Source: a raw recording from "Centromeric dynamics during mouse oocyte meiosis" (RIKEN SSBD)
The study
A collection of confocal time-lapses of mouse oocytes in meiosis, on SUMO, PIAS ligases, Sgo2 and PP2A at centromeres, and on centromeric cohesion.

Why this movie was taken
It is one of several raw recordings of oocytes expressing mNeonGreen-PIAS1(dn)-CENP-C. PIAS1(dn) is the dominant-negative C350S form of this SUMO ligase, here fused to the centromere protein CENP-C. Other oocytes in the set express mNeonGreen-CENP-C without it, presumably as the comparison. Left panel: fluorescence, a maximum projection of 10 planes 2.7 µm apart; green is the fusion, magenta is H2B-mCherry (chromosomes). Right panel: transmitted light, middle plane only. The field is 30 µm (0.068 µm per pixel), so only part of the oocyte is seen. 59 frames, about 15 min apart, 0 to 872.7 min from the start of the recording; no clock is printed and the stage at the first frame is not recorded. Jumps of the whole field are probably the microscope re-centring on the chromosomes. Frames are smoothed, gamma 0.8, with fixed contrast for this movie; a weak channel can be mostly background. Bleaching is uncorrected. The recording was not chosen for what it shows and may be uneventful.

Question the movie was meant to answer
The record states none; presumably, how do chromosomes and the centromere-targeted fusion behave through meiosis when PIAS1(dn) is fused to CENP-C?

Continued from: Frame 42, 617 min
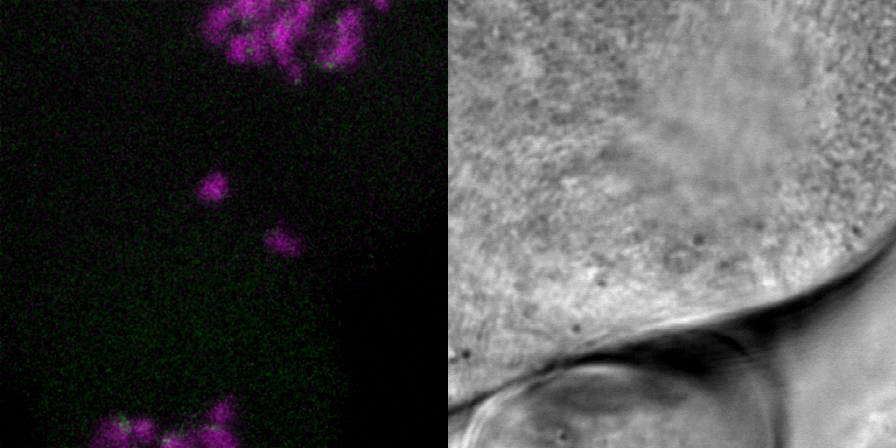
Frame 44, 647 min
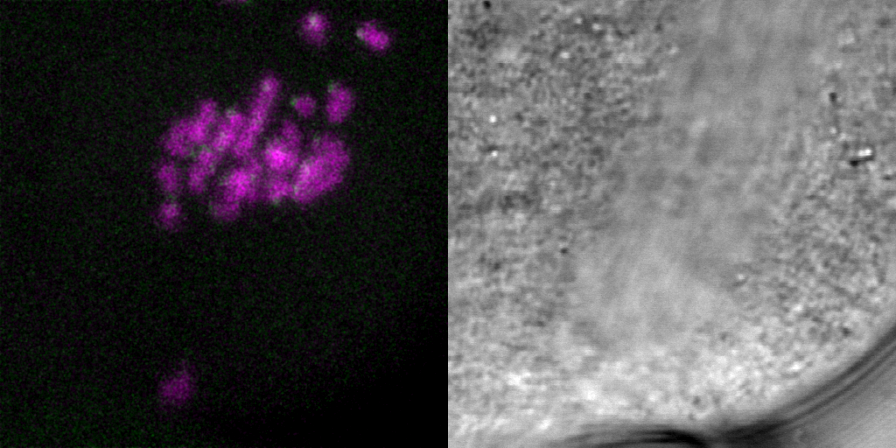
The larger cell appears to have built an elongated, probably bipolar meiosis II spindle, but chromosome alignment on it remains incomplete. With the whole set in view, most chromosomes form a broad, uneven band about 13 µm wide. By 632 min many are elongated with roughly parallel axes, and by 647 min these follow the long axis of a granule-poor zone at least 20 µm long, which has faint lengthwise streaks. The spindle is unlabelled, but this looks more organised than I could judge at 617 min, when the field edge cut the group.

Stray bodies lie on both sides of the band: two beyond one side and one about 17 µm away, near the zone's cortical end. They are probably unaligned chromosomes near opposite poles, or single chromatids from premature cohesion loss. The weak PIAS1(dn)-CENP-C foci cannot distinguish these. Of two strays on the cortical side at 617 min, one remains; the other may have rejoined the band or left the imaged depth. No synchronous anaphase II is visible.

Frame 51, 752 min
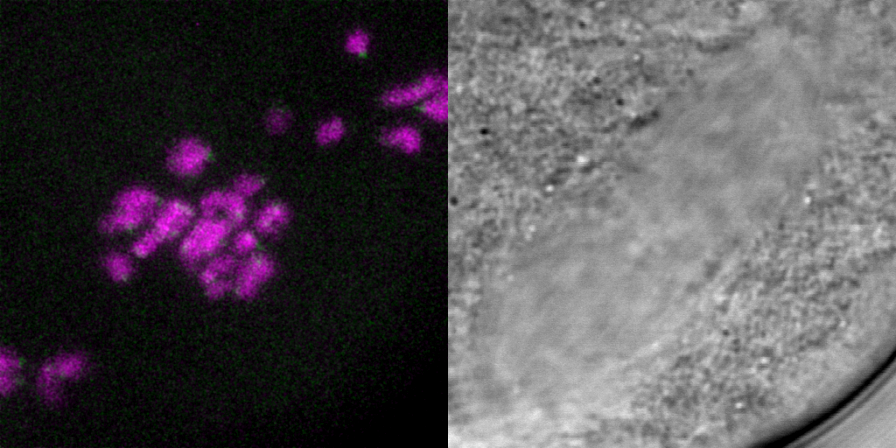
The larger cell keeps its meiosis II spindle, but chromosomes have left the equator for both of its ends, so alignment is worse than at 647 min. From 662 min several small bodies scatter beyond one side of the band. By 692 min about six lie near the other end, and by 752 min the end groups are about 30 µm apart, cut by the field edge. The visible share of chromosomes outside the main group rises from about a fifth at 647 min to between a quarter and nearly half, but then fluctuates without climbing further. A looser central group remains, with many axes along the spindle, so this is piecemeal loss, not synchronous anaphase II.

At 722 min at least 25 bodies can be told apart, against 20 dyads after equal segregation. With strays only about 2 µm wide, this favours premature sister separation: single chromatids cannot bi-orient and tend to drift poleward. Unequal anaphase I or failed congression remain possible, because weak PIAS1(dn)-CENP-C foci do not resolve sister pairs. Two other PIAS1(dn) oocytes that divided also scatter chromosomes along meiosis II, so the pattern recurs.

The granule-poor zone is now about 30 µm long and roughly parallel to the nearby cortex, though still several micrometres from it. Oocyte rolling could contribute.

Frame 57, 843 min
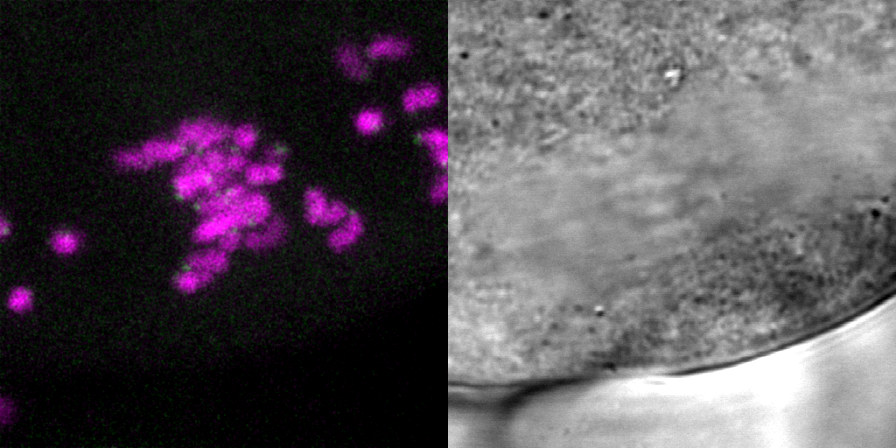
The larger cell still holds a meiosis II M phase, and its chromosomes remain in a fluctuating balance between the spindle equator and the ends, not draining steadily outward. The central group is fairly compact at 767 and 782 min, looser at 797 and 813 min with several bodies at intermediate positions, then regathers into an uneven band about 11 µm long across the granule-poor zone at 843 min, many axes lying along the spindle.

Strays persist near both ends throughout, although the shifting field prevents reliable counts. Several carry a weak PIAS1(dn)-CENP-C focus on their equator-facing side, perhaps because they lie beyond a pole or are attached toward the far one. Unstable attachments, as expected for single chromatids, could produce this shuttling, but unresolved sister pairs leave cohesion loss unproven.

No synchronous anaphase II occurs; unfertilised oocytes normally arrest here because Emi2 restrains APC/C.

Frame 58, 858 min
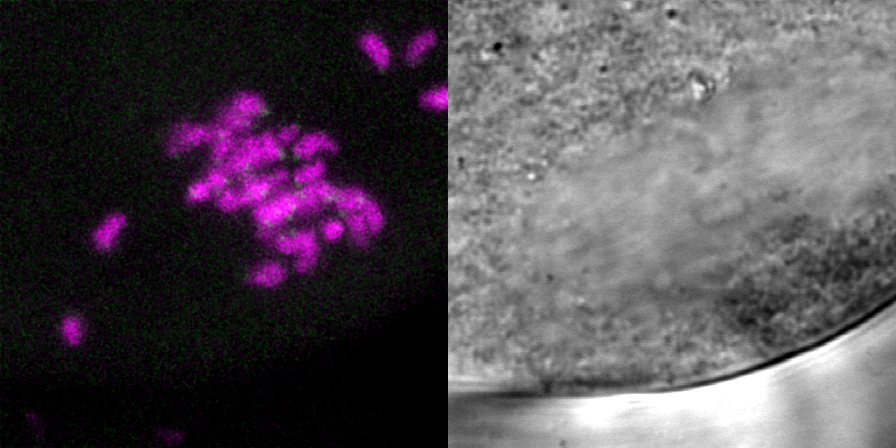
The larger cell stays in meiosis II M phase, and the equatorial side of its fluctuating balance is ahead for now. The cluster of two or three chromosomes that stood apart at 843 min now joins the central band, which runs about 14 µm across the granule-poor zone and roughly 10 µm along it. Many elongated chromosomes in the band share the long-axis direction of the zone, as expected if kinetochore microtubules pull them along the still unlabelled spindle. The band is too thick and uneven to be a metaphase plate, so this is another regathering, not completed alignment.

The two nearest strays on one side keep about the same distance from the band's centre, and at least three bodies remain beyond the other side; others may have left the shifted field. These strays could be single chromatids or unaligned dyads, since PIAS1(dn)-CENP-C foci are too weak to reveal sister pairs. No synchronous anaphase II occurs.

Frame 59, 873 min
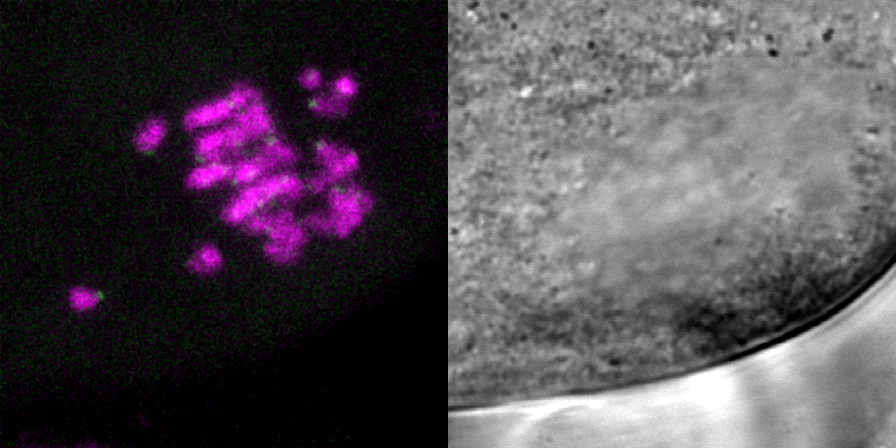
The larger cell ends the recording still in meiosis II M phase, its equatorial group better ordered but incomplete. Four or five elongated chromosomes, up to about 5 µm long, now stack with parallel axes along the spindle direction, a pattern that could reflect stronger kinetochore pulling. Several others lie to one side across a gap of 1-2 µm, so this is still not a metaphase plate.

The clearly imaged outlying chromosomes are closer to the band: their overall span falls from about 29 to 22 µm, and the granule-poor zone also looks shorter. At least one faint body, probably a chromosome out of focus, still lies near the field edge and would bring the span to about 27 µm, so part of the fall is strays leaving the imaged depth. Spindle shortening, inward movement of strays, or tilting of the spindle during the cell's evident shift could each contribute; there is no later frame to decide.

A few strays show a PIAS1(dn)-CENP-C focus, but sister pairs remain unresolved. Persistent misalignment fits weakened centromeric cohesion after an early anaphase I, yet failed attachment would look similar. Both other PIAS1(dn) oocytes seen to divide also ended with stray chromosomes, but the two CENP-C oocytes examined never left meiosis I, so no meiosis II control is available to tie this to the fusion.

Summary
A mouse oocyte matures by condensing 20 bivalents, attaching them to a spindle, releasing arm cohesin at anaphase I, then holding sister chromatids together in meiosis II. This oocyte began with an intact nucleolus and the fusion probably shut out of the nucleus (0 min). By 15 min the nucleolus had gone and the fusion coated the chromosomes; the coating peaked at 45 min, then cleared to leave centromere foci (90-150 min). Bivalents reshuffled for hours, acquired a shared axis (166-286 min), and gathered into a smaller group without a plate. They separated synchronously by 361 min, and the oocyte divided into two large cells with a boundary by 421 min, while the fusion briefly recoated chromatin. Both chromosome sets stayed condensed, without visible nuclei. The larger cell organised a probable meiosis II spindle (632-647 min), but chromosomes left its equator (662-692 min) and then shifted between equator and ends. It ended with an ordered but incomplete band and outlying chromosomes, and no synchronous anaphase II.

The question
Partly. With PIAS1(dn) fused to CENP-C, this oocyte kept its bivalents joined through prometaphase I (20 bodies at 271 min), entered anaphase I without a visible plate (346-376 min), and never aligned all chromosomes in meiosis II (647-873 min). At least 25 bodies at 722 min, with small strays, favour some premature sister separation, but unequal segregation or failed alignment remain possible. Two same-day CENP-C oocytes packed their bivalents into a band about 4 h after breakdown, then stayed in meiosis I to the end. Of three other PIAS1(dn) oocytes, two aligned, divided about 5.5-6.5 h after breakdown and scattered chromosomes in meiosis II; one aligned late and did not divide. So meiosis II scatter recurs in all three that divided, while the missing meiosis I plate does not. The cause stays open: the controls examined never reached meiosis II, and SUMOylation was not measured.

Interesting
1. Anaphase I began about 5.5 h after envelope breakdown, before alignment; another mouse strain extrudes polar bodies at 7.5-9.5 h [PMC2082075]. The spindle checkpoint may be weak or have been satisfied without a plate. The timing is fairly secure and recurs in a second PIAS1(dn) oocyte; the cause is a guess. Test Mad2 at kinetochores, securin destruction and nocodazole arrest, in controls that do divide.

2. The division ran parallel to the nearby cortex and produced an abnormally large polar body, whose chromosomes stayed condensed and formed a dense bar by 572 min. Early anaphase may have pre-empted spindle migration, and the polar body may have inherited enough cytoplasm to sustain M phase. The large size is secure; the causes are not. Label microtubules and actin, delay anaphase, and measure Cdk1 activity in both cells.

3. The fusion coated chromosome arms at breakdown, cleared to centromeres (15-150 min), and recoated chromatin briefly after anaphase I (about 406-436 min). CENP-C alone coats arms at breakdown too, so this is probably a property of excess CENP-C, perhaps favoured when Cdk1 is low. What differs is earlier: CENP-C alone marks centromeres before breakdown, but the PIAS1(dn) fusion does not. The redistribution is fairly secure; the Cdk1 link is a guess. Inhibit Cdk1, lower expression, and use FRAP to measure exchange.

